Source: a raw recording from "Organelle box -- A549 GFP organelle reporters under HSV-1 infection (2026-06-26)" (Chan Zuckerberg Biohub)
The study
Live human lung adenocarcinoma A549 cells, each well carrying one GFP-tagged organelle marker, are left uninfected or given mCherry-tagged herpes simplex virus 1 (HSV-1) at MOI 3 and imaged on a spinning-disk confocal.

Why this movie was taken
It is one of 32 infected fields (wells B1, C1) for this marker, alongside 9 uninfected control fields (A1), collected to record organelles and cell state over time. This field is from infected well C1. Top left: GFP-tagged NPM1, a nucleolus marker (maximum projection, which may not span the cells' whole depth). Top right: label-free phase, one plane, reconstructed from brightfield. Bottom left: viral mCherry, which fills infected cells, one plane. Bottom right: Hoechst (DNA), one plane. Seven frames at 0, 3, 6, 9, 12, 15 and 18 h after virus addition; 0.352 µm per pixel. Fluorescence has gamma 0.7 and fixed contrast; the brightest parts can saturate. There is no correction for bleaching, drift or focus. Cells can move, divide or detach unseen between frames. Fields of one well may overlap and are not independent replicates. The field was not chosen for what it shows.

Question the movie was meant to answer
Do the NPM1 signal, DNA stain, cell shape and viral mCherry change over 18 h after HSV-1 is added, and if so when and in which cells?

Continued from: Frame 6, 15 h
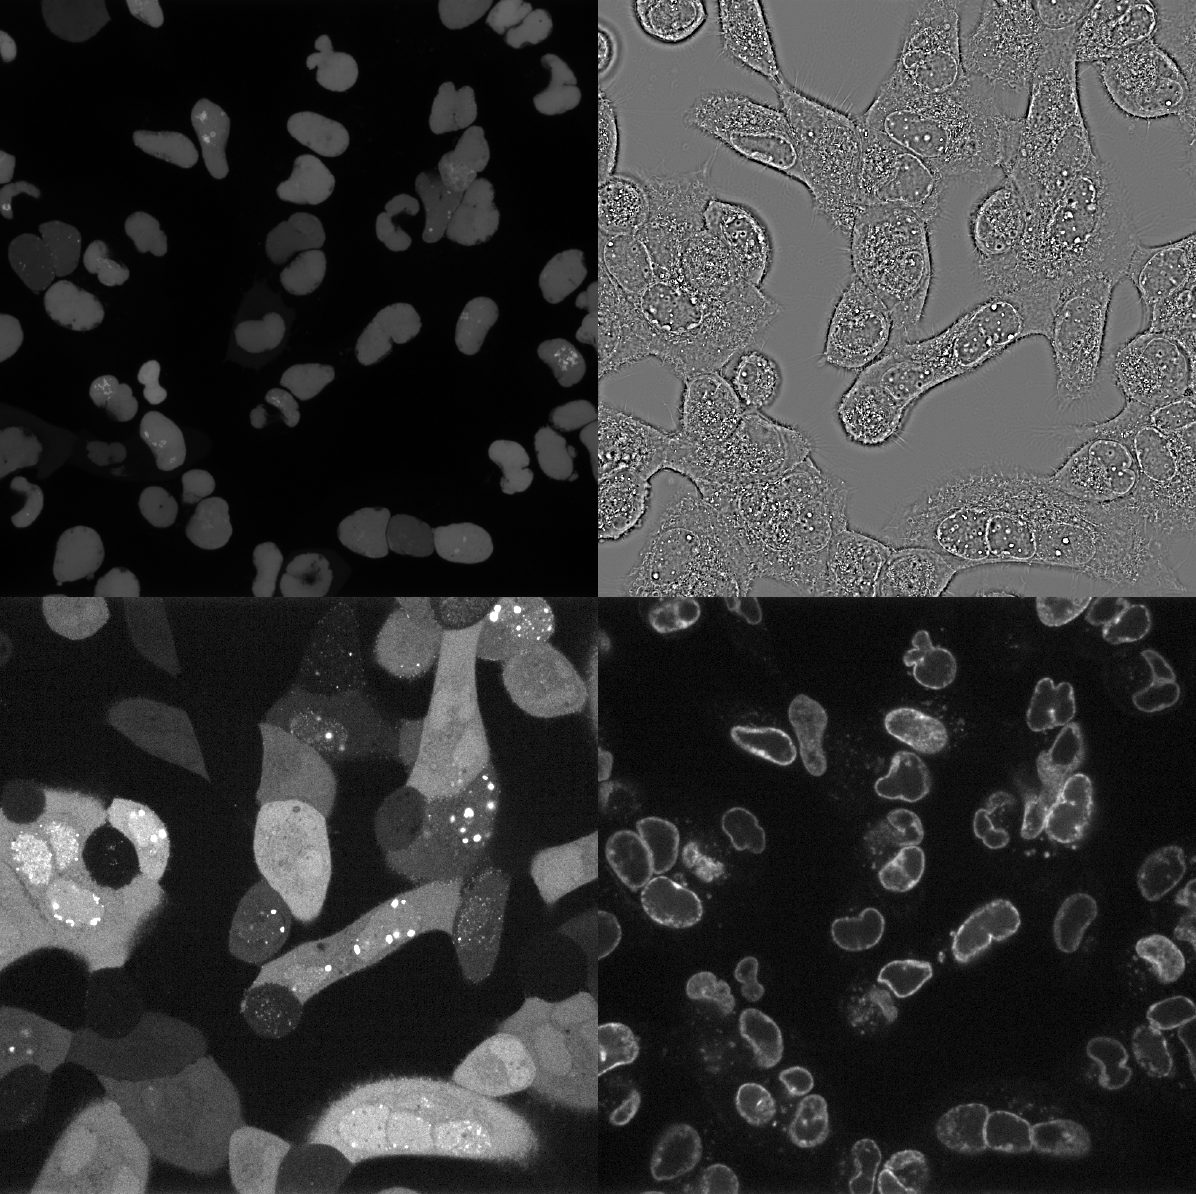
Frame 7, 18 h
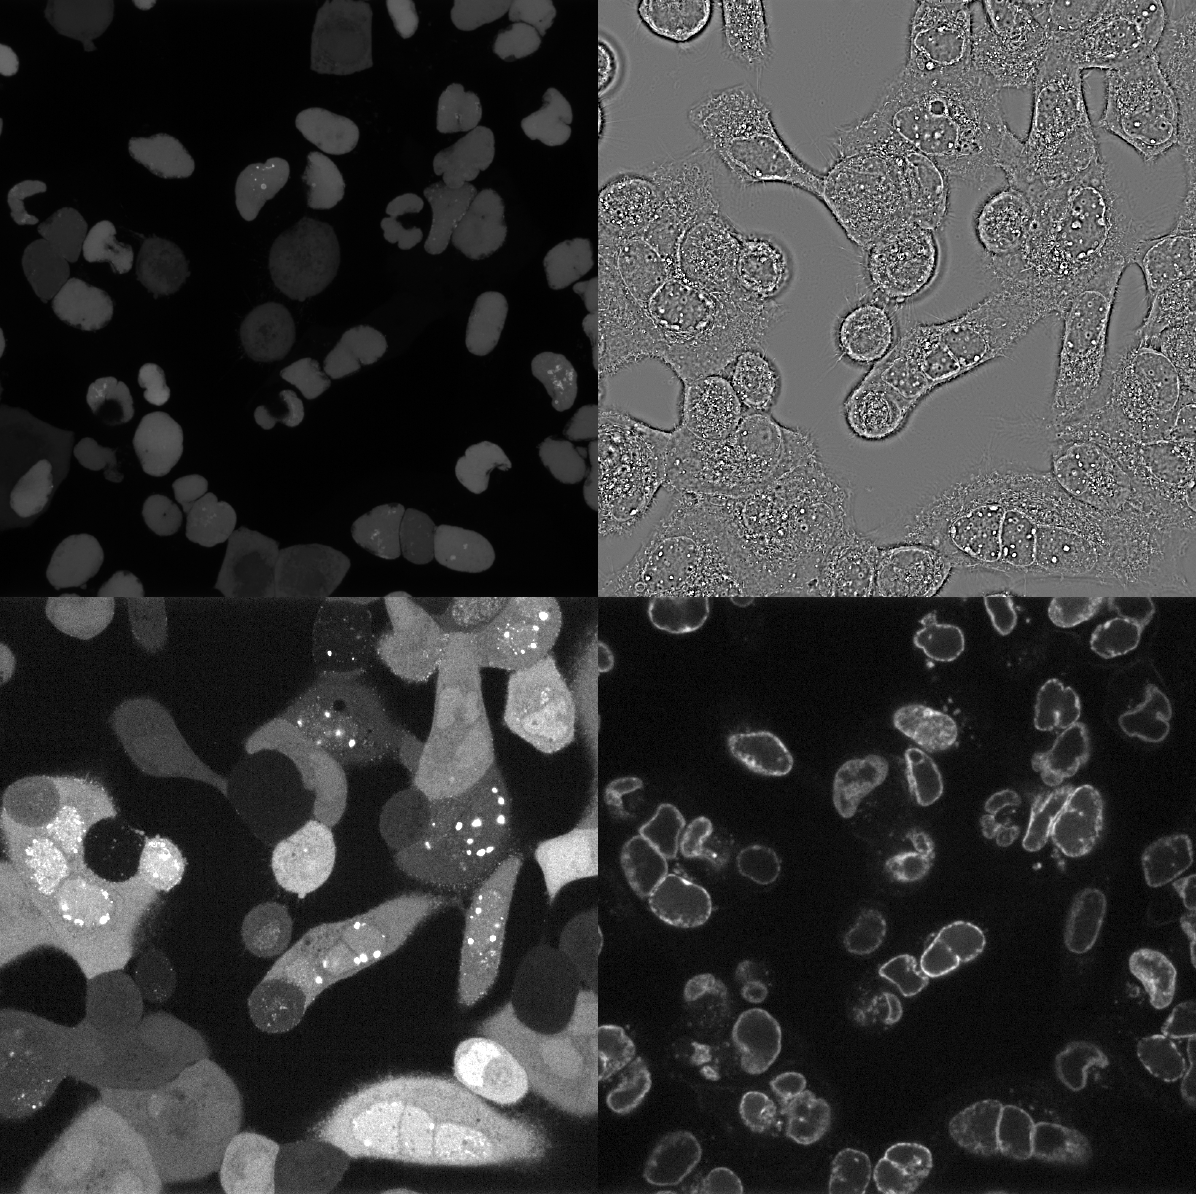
Nuclear containment of NPM1 fails in more infected cells, often alongside collapse of cell shape. The central cell that leaked at 15 h has rounded up, and its NPM1 now spreads almost evenly through the cell. The bright cell above it and the bright cell on the left island have also rounded and dispersed NPM1. At the bottom edge a second cell now leaks beside the one that leaked at 15 h, and a speckled cell at the top leaks too, so the leak does not simply track mCherry brightness. Hoechst rims persist in several of these cells, so NPM1 escapes while chromatin remains enclosed. Uninfected cells also release NPM1 to the cytoplasm, but mainly around division; these rimmed interphase nuclei are different. In other work HSV-1 infection disrupts the lamina (PMC13757682); a permeable envelope, failed import or early death could each explain this.

The top-left cell that kept NPM1 bodies at 15 h has probably retracted into the central group. It has at most very faint mCherry and keeps some bodies without a clear Hoechst rim. A dim cell near the right edge likewise keeps many NPM1 clusters. Shape can thus change without full nucleolar loss, and the remaining nucleoli are found in weakly expressing cells. Uninfected fields still hold chunky nucleoli in a spread sheet at 18 h, so the lasting nucleolar dispersal and retraction seen here are associated with infection.

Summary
GFP-NPM1 concentrates in nucleoli during ribosome assembly, so its distribution reports nucleolar organisation while HSV-1 takes over the nucleus. At 0 h, most A549 cells in a nearly confluent sheet held chunky NPM1 bodies and finely textured chromatin. By 3 h, many nucleoli had become granular before any mCherry appeared, and one cell had rounded. At 6 h, three cells expressed faint mCherry, some nuclei had Hoechst rims and the sheet began opening. By 9 h, about half of the nuclei lay in mCherry-positive areas, and cells had retracted into islands and cords. At 12 h, more than four in five did, most nuclei had chromatin rims and diffuse NPM1, and a first mCherry-positive cell with a rimmed nucleus had NPM1 in its cytoplasm. The cleared interiors are probably viral replication compartments. At 15 h, mCherry brightened, gathered into more foci, and most remaining nucleoli dissolved. By 18 h, several cells had NPM1 in the cytoplasm and some had rounded. A few cells with little or no mCherry persisted, at least two retaining nucleolar bodies.

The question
All four features change. NPM1 loosens in most nuclei by 3 h and becomes largely diffuse by 12–15 h, its share of a typical nucleus in bright bodies falling from about 26% at 0 h to 8% at 9 h and none by 12 h. Chromatin margination is clear in some cells at 6 h and widespread by 12 h; shape changes start in one cell at 3 h, open gaps at 6 h and are extensive at 9 h; mCherry appears at 6 h and spreads through 18 h. Three uninfected fields show no mCherry, keep chunky NPM1 bodies and unmarginated chromatin, and fill their gaps through 18 h, while two other infected fields show similar loosening and retraction. The changes, including the early loosening, therefore go with virus addition rather than staining or imaging; whether each needs viral gene expression is not shown. Within the field the coupling to mCherry is loose: some cells show rims or retraction with little or none, while bright cells can temporarily keep clusters. Focus limits intensity comparisons, and three-hour gaps hide the order of events and some cell identities.

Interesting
1. NPM1 enters the cytoplasm of mCherry-positive cells, one at 12 h and several at 15–18 h, while Hoechst rims often persist. This may mean a leaky envelope, failed import or early death. Uninfected cells show cytoplasmic NPM1 mainly around division, which probably explains the one such cell at 0 h, but not these rimmed nuclei. The redistribution is clear; its cause is uncertain. Test with an import reporter, lamin imaging and a viability dye at shorter intervals.

2. Nuclei that seem to share one mCherry-filled cytoplasm hold unequal NPM1. The bottom cell has two nuclei at 6 h and apparently three by 9 h, the middle one dimmer through 18 h. The original pair was already unequal at 0 h, so the inequality itself need not be viral; gain of the third nucleus by fusion is possible. Confidence is moderate, since overlap could mislead. Test with membrane labelling, mixed-colour cells and NPM1 photobleaching.

3. mCherry forms bright foci, sometimes in cells with weak diffuse signal (9–18 h), and becomes enriched in some nuclei from 12 h. The foci could be viral assemblies, aggregates or reporter in lysosomes. They are clear, their identity unknown. Test with viral-protein and lysosome markers, and a viral DNA-synthesis inhibitor.

